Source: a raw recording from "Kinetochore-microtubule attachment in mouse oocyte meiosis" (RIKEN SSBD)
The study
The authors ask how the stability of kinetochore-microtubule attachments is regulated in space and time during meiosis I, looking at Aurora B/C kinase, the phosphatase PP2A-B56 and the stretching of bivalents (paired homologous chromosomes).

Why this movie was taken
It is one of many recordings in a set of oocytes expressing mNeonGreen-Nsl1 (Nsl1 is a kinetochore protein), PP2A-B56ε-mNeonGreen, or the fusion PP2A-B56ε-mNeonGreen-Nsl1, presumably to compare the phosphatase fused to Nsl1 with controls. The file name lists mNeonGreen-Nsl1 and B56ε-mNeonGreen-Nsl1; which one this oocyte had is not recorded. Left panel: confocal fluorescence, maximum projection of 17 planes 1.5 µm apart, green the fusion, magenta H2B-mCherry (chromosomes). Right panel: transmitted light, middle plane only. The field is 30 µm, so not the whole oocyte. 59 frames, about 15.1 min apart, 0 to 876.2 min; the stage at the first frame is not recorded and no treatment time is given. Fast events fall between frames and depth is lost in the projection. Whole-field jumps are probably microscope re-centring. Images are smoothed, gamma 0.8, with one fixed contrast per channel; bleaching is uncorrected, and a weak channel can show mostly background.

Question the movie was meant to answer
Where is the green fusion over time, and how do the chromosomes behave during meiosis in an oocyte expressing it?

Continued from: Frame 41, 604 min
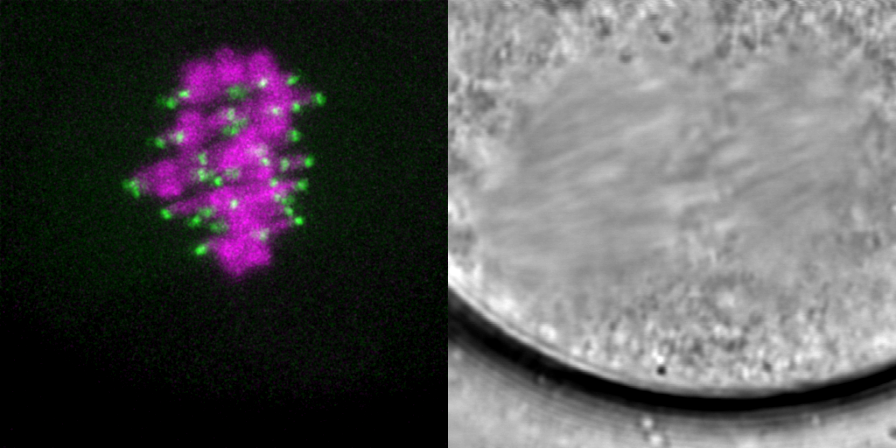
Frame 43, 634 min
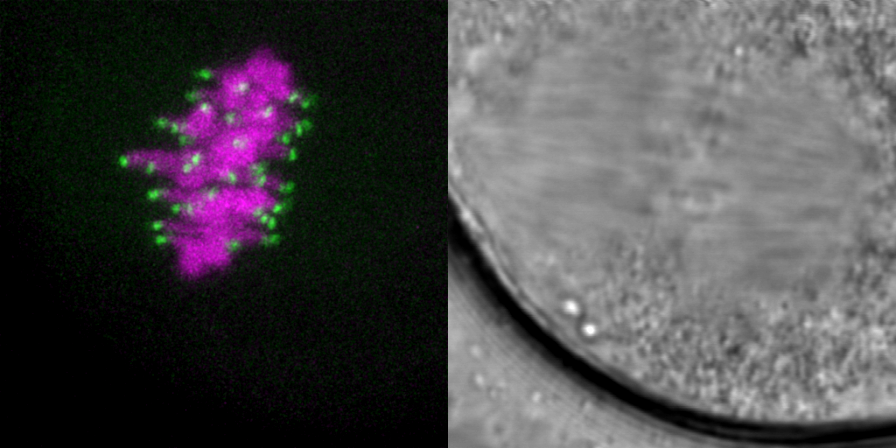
The oocyte still holds its homologues together about 9.5 h after envelope breakdown, and the displaced bivalent's chromatin has been drawn back toward the band. If correctly followed, its outer kinetochore dot still leads neighbouring dots by about 2 µm, but it now tips a thin chromatin arm 3–4 µm long, already slender at 619 min, instead of capping a broad lobe. The arm has probably been stretched again between opposing pulls; tilt could exaggerate this. Kinetochore dots elsewhere form cleaner rows on both faces, and the band lies somewhat closer to perpendicular to the spindle, though still staggered.

Spindle streaks turn by about 25–30°, and this time the nearest margin swings similarly, so whole-oocyte rolling could account for much of the turn. One spindle end now lies roughly 3 µm from the cortex instead of about 6 µm, while the chromosomes approach little. This modestly strengthens pole-first migration, although a changed view could contribute. The fusion remains at kinetochores, without anaphase.

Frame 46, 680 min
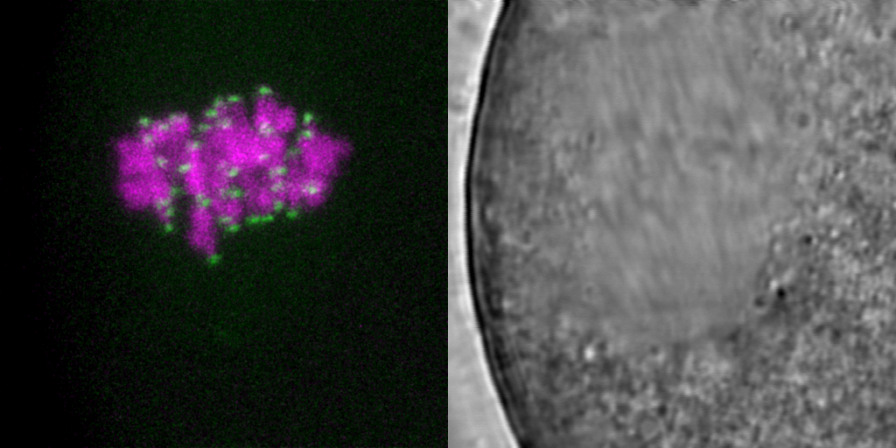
The oocyte still holds its homologues together about 10.4 h after envelope breakdown, while its spindle makes a large turn. Streaks and chromosomes swing together by roughly 65°, mostly by 665 min, and the nearest margin swings about 50° the same way. Whole-oocyte rolling therefore explains most of it, with a smaller pivot of the spindle itself. The spindle now lies closer to parallel with the cortex, its chromosomes barely nearer, which weakens the case for pole-first migration.

The band turns no further than the streaks, so the bivalents are no better levelled than at 634 min. The old thin arm is shorter by 650 min and then indistinct. On the opposite face, another bivalent extends, its kinetochore dot about 2–3 µm beyond its neighbours by 680 min. A dot about 4 µm behind suggests a whole displaced bivalent, though overlap obscures its limits. Bi-oriented chromosomes thus still shift toward either pole.

The fusion remains at kinetochores, but from 665 min its dots are roughly a quarter dimmer while H2B-mCherry is not. Partial loss from kinetochores is possible, as is a change in depth or view. There is no anaphase.

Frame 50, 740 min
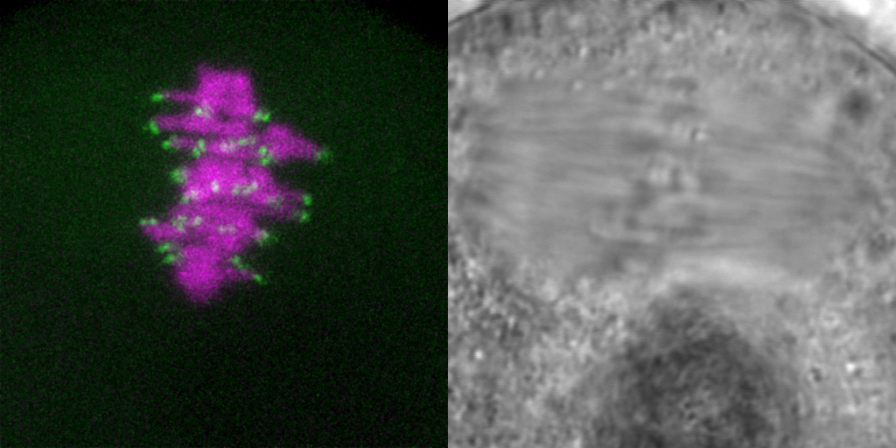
The oocyte's bivalents now look more uniformly stretched between the poles, about 11.4 h after envelope breakdown, with homologues still joined. The protrusion seen at 680 min no longer stood out by 695 min. From 710 min, thin chromatin arms tipped by kinetochore dots, several in close sister pairs, appear on both faces and continue into chromatin at the midzone. By 740 min some reach 2–3 µm beyond the bulk chromatin, and the band lies nearly perpendicular to the spindle streaks. Strong opposing pull resisted by chiasmata would explain this, although a more side-on view probably sharpens it. One bivalent still reaches further poleward than its neighbours, so alignment is imperfect.

The spindle turns by roughly 110°, mostly after 695 min, but the nearest margin swings almost as far, so whole-oocyte rolling explains most of it. The spindle ends parallel to the cortex, its chromosomes only 1–2 µm nearer. The fusion still marks kinetochores, and its diffuse signal is rising throughout the oocyte. Bi-orientation has therefore not yet led to anaphase, but this delay cannot identify the construct.

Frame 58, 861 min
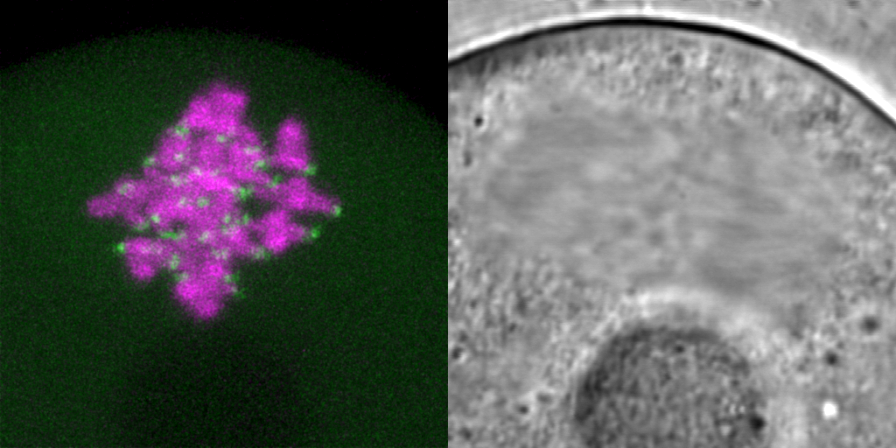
The oocyte is losing the alignment it had reached at 740 min, while its bivalents still appear joined about 13.5 h after envelope breakdown. Thin, dot-tipped chromatin arms persist at 755 min. The band is no deeper up to 816 min, though single bivalents begin to stand out from it; from 831 min it clearly loosens, and by 846 min three chromatin masses stand out toward one pole. At 861 min the group spans about 17 µm along the spindle, up from about 12. The outlying masses carry outer kinetochore dots, with other dots on their inner sides, favouring displaced whole bivalents over homologues separating in anaphase, although overlap obscures ownership. On the opposite side, a chromatin arm points poleward with no dot at its tip, so a kinetochore is probably not leading it.

Uneven opposing pulls, or spindle changes during prolonged metaphase, could cause this; weaker streaks may instead reflect focus or tilt. No division has begun. In other mouse oocytes anaphase and polar body extrusion come about 7–9 h after envelope breakdown (PMC6168559), and three other oocytes of this set separated their chromosomes at about 5–7 h. This one is therefore clearly delayed, perhaps by checkpoint signalling or imaging stress. The fusion still marks kinetochores, against a brighter diffuse signal.

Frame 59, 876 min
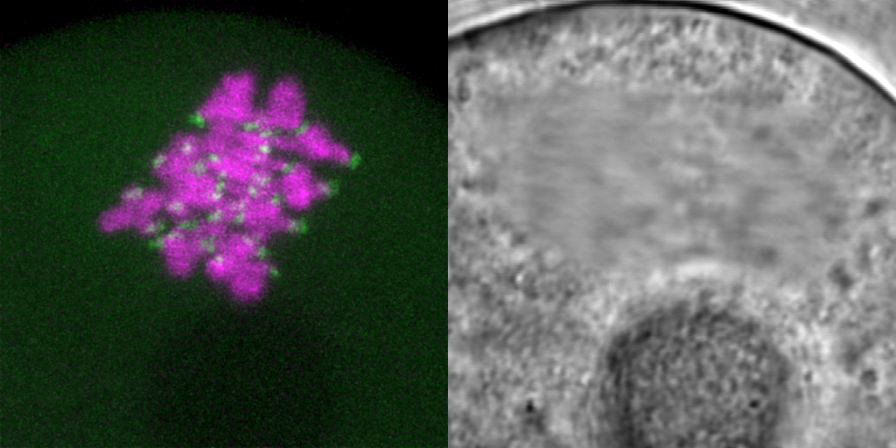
The oocyte ends the recording still in meiosis I about 13.7 h after envelope breakdown, with displaced bivalents held between both poles and no division. The chromosome group still spans about 17 µm along the spindle, so the loosening seen at 861 min has neither recovered nor grown. Two outlying bivalents now show kinetochore dots at opposite ends, roughly 3–4 µm apart, strengthening the reading of displaced whole bivalents over separated homologues. On the opposite side the arm without a tip dot persists, its nearest dots 2–3 µm behind, consistent with an arm not led by its kinetochore.

The chromosome group turns by about 10–15°, but comes no nearer the cortex. Spindle streaks are clearer on one side, making focus or tilt likelier than spindle loss for their earlier weakness.

The fusion has marked kinetochores since condensation, but its dots are now about a third dimmer than at 483–650 min, and the diffuse cytoplasmic signal that had faded in mid-movie is back. Early attachments were remodelled and most bivalents eventually bi-oriented, yet no anaphase followed. Checkpoint signalling, altered phosphatase activity or imaging stress could explain this; without the construct's identity, the movie cannot choose.

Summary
In meiosis I, a spindle pulls the two homologues of each bivalent toward opposite poles while chiasmata hold them together, and attachments are remodelled until pulls oppose. This oocyte began in prophase arrest. Chromatin condensed by 45 min, the envelope broke down between 45 and 60 min, and compact bivalents formed by 106 min. Kinetochore pairs stretched and relaxed reversibly at 136–181 min, and bi-orientation spread from 196 min. A stray bivalent, apparently pulled toward one pole at 242 min, had dots at both ends by 257 min. Bivalents gathered into a near-metaphase band by about 468 min but stayed staggered. The spindle repeatedly turned, partly through whole-oocyte rolling. Its chromosomes drifted unevenly from about 18 to 12 µm from the nearest margin between 483 and 876 min, but the spindle ended parallel to the cortex. The band lay most nearly perpendicular to the spindle at 710–770 min, with thin, dot-tipped chromatin arms on both faces. It loosened clearly from 831 min, and chromosomes spanned about 17 µm at 861–876 min. No anaphase or polar body was seen.

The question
Partly answered. The fusion begins in nuclear granules and large bodies (0 min), then marks kinetochores from condensation to the end (106–876 min). Its diffuse signal fades from about 180 min to the display floor by 332 min, while kinetochore dots brighten; it returns from about 574–604 min and is high by 770 min. From 665 min the dots dim, by about a third at the end, though H2B-mCherry does not. Chromosomes congress and mostly bi-orient (242–529 min), remain staggered (604 min), stretch strongly (740 min), then lose alignment (831–876 min) without dividing. Three other oocytes of the set separated their chromosomes about 5–7 h after envelope breakdown, so this one, undivided at 13.7 h, is an exception. The movie cannot show whether PP2A-B56ε causes any of this: every construct is unrecorded, microtubules and kinase activity are unlabelled, and this is one oocyte. Overlap in projection also limits pairing of kinetochores.

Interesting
1. Alignment fails late: from 831 min bivalents spread along the spindle, and at 876 min several outer chromatin masses have dots mainly on their inner sides, unlike the flanking rows at 529 min. Tension loss, weakened cohesion or altered attachments could explain this. I am confident of the disorder, not its cause. Test with labelled tubulin, cold-stable microtubule assays, cohesin staining and sparser imaging.

2. The diffuse signal falls and then rises again, and kinetochore signal drops late. Another oocyte of the set that divided shows the same fall and rise, so this rhythm alone does not explain the arrest. Continued expression, kinetochore release or autofluorescence are possible. I am confident of the rise and fairly confident of the kinetochore dimming, though depth could contribute. Test by quantifying unprocessed stacks beside uninjected oocytes, and by photobleaching kinetochores to measure turnover.

3. A round, granular body about 12 µm wide lies beside the spindle at the end, with reduced diffuse signal. A similar dark body, probably the same one, sat against the nucleus at 0 min, left view after 317 min and re-entered at 710 min. Similar round bodies occur in the three oocytes that divided, so it probably does not block division; a droplet left by injection is likely, a vacuole or lipid inclusion possible. Test with lipid dyes, injection controls and spindle tracking in oocytes with and without it.

